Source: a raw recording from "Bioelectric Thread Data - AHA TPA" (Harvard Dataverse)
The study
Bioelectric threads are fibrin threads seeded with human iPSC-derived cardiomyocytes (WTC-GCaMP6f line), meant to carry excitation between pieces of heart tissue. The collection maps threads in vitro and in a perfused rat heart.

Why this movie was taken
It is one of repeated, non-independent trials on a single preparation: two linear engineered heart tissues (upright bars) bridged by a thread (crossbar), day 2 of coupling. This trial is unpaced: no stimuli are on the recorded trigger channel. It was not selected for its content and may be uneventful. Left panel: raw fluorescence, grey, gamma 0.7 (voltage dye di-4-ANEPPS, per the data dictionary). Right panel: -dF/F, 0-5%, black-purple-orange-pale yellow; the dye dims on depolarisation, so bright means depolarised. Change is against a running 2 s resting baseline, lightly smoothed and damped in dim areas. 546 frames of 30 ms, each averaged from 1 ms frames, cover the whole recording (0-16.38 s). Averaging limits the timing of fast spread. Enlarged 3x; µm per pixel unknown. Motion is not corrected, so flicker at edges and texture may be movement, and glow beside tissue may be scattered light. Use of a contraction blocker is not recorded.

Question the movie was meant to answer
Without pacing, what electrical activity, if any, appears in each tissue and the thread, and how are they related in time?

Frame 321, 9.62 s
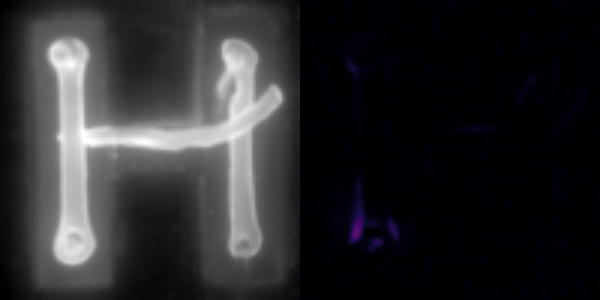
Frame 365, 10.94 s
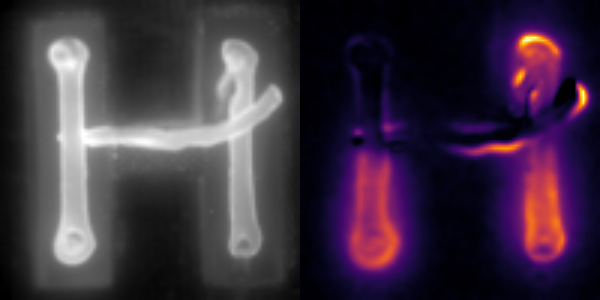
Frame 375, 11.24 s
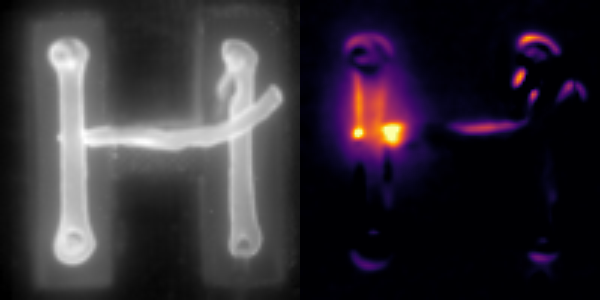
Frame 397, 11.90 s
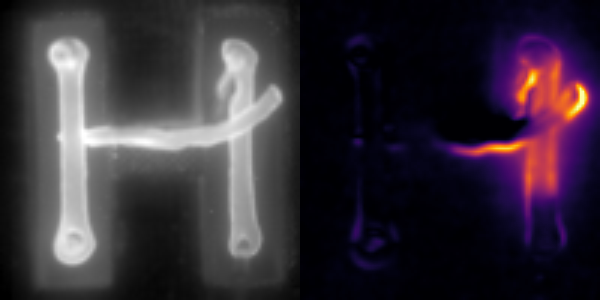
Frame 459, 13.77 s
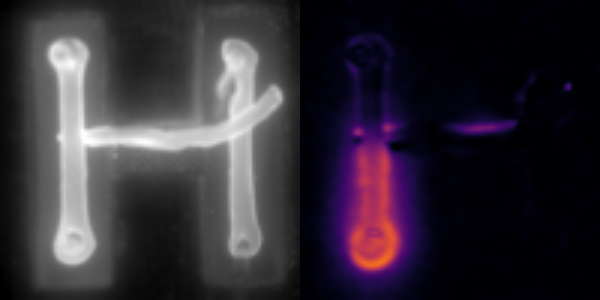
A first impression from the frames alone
The thread's entrance fires late when a beat comes early, while the host shaft has already passed it. Seen: at 11.21 s and again at 14.94 s the left shaft is depolarised above the junction while the thread's inner root is dark or only just lighting; the root is strong by 11.24 s and 15.09 s. In the rested beat at 14.01 s the root is already saturated at a comparable stage. Both beats at roughly 0.9-1.0 s spacing do this; the rested lower-led beats do not. Established: a small or poorly coupled bundle fed by a larger one, with incompletely recovered sodium channels, conducts late and can then block. Inference: the root is the weak link where higher rates would drop beats. The delay is repeated and localised, but the step differs by only about 0.1 s and only about half of the frames look distinct.

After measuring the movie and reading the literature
Early beats enter the tissue bridge late
In one preparation, all five heartbeats that came about one second after the last entered the heart-cell thread joining two lab-grown tissues about a tenth of a second later than rested beats, and in one recording at faster pacing every second wave failed to enter it.

First, what could not be tested: the 1 ms frames, motion correction, a contraction blocker, graded paired stimuli and other preparations are not available. The cellular cause is therefore open. The display averages 30 ms, clips at 5% and uses a running baseline; these cannot easily create a 0.1 s delay that also appears in raw fluorescence and at three thresholds.

Two strips of engineered human heart tissue are joined by a thread seeded with heart cells. The first reader saw that when a spontaneous beat comes early, the wave climbs the left strip past the thread before the thread's root lights. The frames confirm it in both early beats and not in the rested one.

Timed from just below the junction, 11 rested beats in four movies reach the root in 0.217±0.016 s and 5 early beats in 0.326±0.012 s, with no overlap; a beat at 2.02 s is intermediate. The thread beyond adds only 0.02-0.03 s. Early beats occur in three of the four unpaced movies and all five show the delay.

The step is not confined to the thread. The host strip above the junction is also about 0.04 s late, so the root's own extra lag is 0.065-0.083 s. Still, order reverses: rested, the root leads the upper strip by 0.051 s; early, it trails by 0.014 s. The exit into the right tissue adds another 0.04 s. Waves coming from above show a smaller change, and none is early enough for a direct test.

The reader's prediction that faster rates would drop beats at the root has one test, movie 045 at 1.5 Hz. Of 11 waves that can be followed up the left strip, 6 enter the thread and 5 do not, in strict alternation; in the missed windows the root shows 0.23-0.29% against 4.6-4.8%. This supports block at the entrance in that recording. It does not show what rate the thread itself could follow, and the tissue may have deteriorated by then.

I read the junction as a low-safety contact that recovers slowly. Weak coupling, poorly excitable root cells, load and sodium-channel recovery remain rival causes.

The nearest paper I opened maps the rabbit AV node, where a step at the atrial boundary lengthens before block while conduction beyond changes little (PMC10154624). New engineered grafts following their host intermittently are also known (PMC12477673). The dataset record reports only successful propagation, and I found no source paper. What remains is a new case: this behaviour at the entrance of an engineered bridging thread, in one preparation.

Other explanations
1. Motion or residual contraction: the late upstroke is seen along the whole thread and in the right tissue (+0.17 s), shifts at most 0.1 pixel, wide raw ROIs agree. True motion correction and a blocker are not available. About 4%.
2. Averaging, display or resting-baseline processing: the effect is about 3.6 frames, is in raw fluorescence, and is threshold-independent. About 2%.
3. Restitution throughout a slow junction region including the host shaft: partly true (about 0.04 s shared). It cannot give the reversal of root and upper-shaft order, nor 5 of 11 waves passing the shaft but not the root. About 12% as the main account.
4. Wave direction or origin: direction matters, so only lower-led beats are compared. No upper-led beat under 1.5 s exists to test it. About 2%.
5. Thread light mixing into shaft rows 40-50 (two-step upstrokes): spoils those rows, not row 56, row 28 or cols 31-70.
6. 045's left tissue is paced, changed in look near its lower end, and has lower shaft signal, so its block may reflect later deterioration as well as rate.

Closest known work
Nearest: PMC10154624 (passages opened), optical mapping of rabbit AV node. A step delay at the atrium-node boundary lengthens with prematurity and rapid pacing (26 to 89 ms over four beats) before block while conduction beyond is fairly stable. Same pattern; native node. Left as new: the same behaviour at an engineered thread's entrance.
PMC12477673 (passages opened): human engineered tissues placed in rabbit heart, intermittent entrainment at 2:1-4:1, delays near 90 ms; calcium signals, no gap-junction evidence, no mapping through an entrance in the passages read.
PMC5874259 (passages opened): review of rate-dependent functional block from source-sink mismatch at infarct isthmus boundaries.
PMC6864514 (passages opened): pacemaker spheroids and source-sink mismatch in culture; no premature-beat test of a bridge in the passages read.
PMC6004416 (passages opened): stem-cell cardiomyocytes on fibrin microthreads; velocity along the thread only in the passages read.

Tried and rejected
Duplicate frames and bulk motion as causes. First root ROI lay below the thread and was replaced by rows 44-48. Shaft rows 40-50 rejected as references because thread light mixes in. The apparent backward hook in the 045 kymograph is not claimed as reflection. 053's missing beat also lacks activity in the paced tissue, so it is not entrance block. My earlier wording that 12 of 12 shaft waves pass and 6 enter was corrected to 11 assessable waves. The claim that the entrance rather than the thread sets the rate limit was withdrawn, because the thread alone was not challenged.

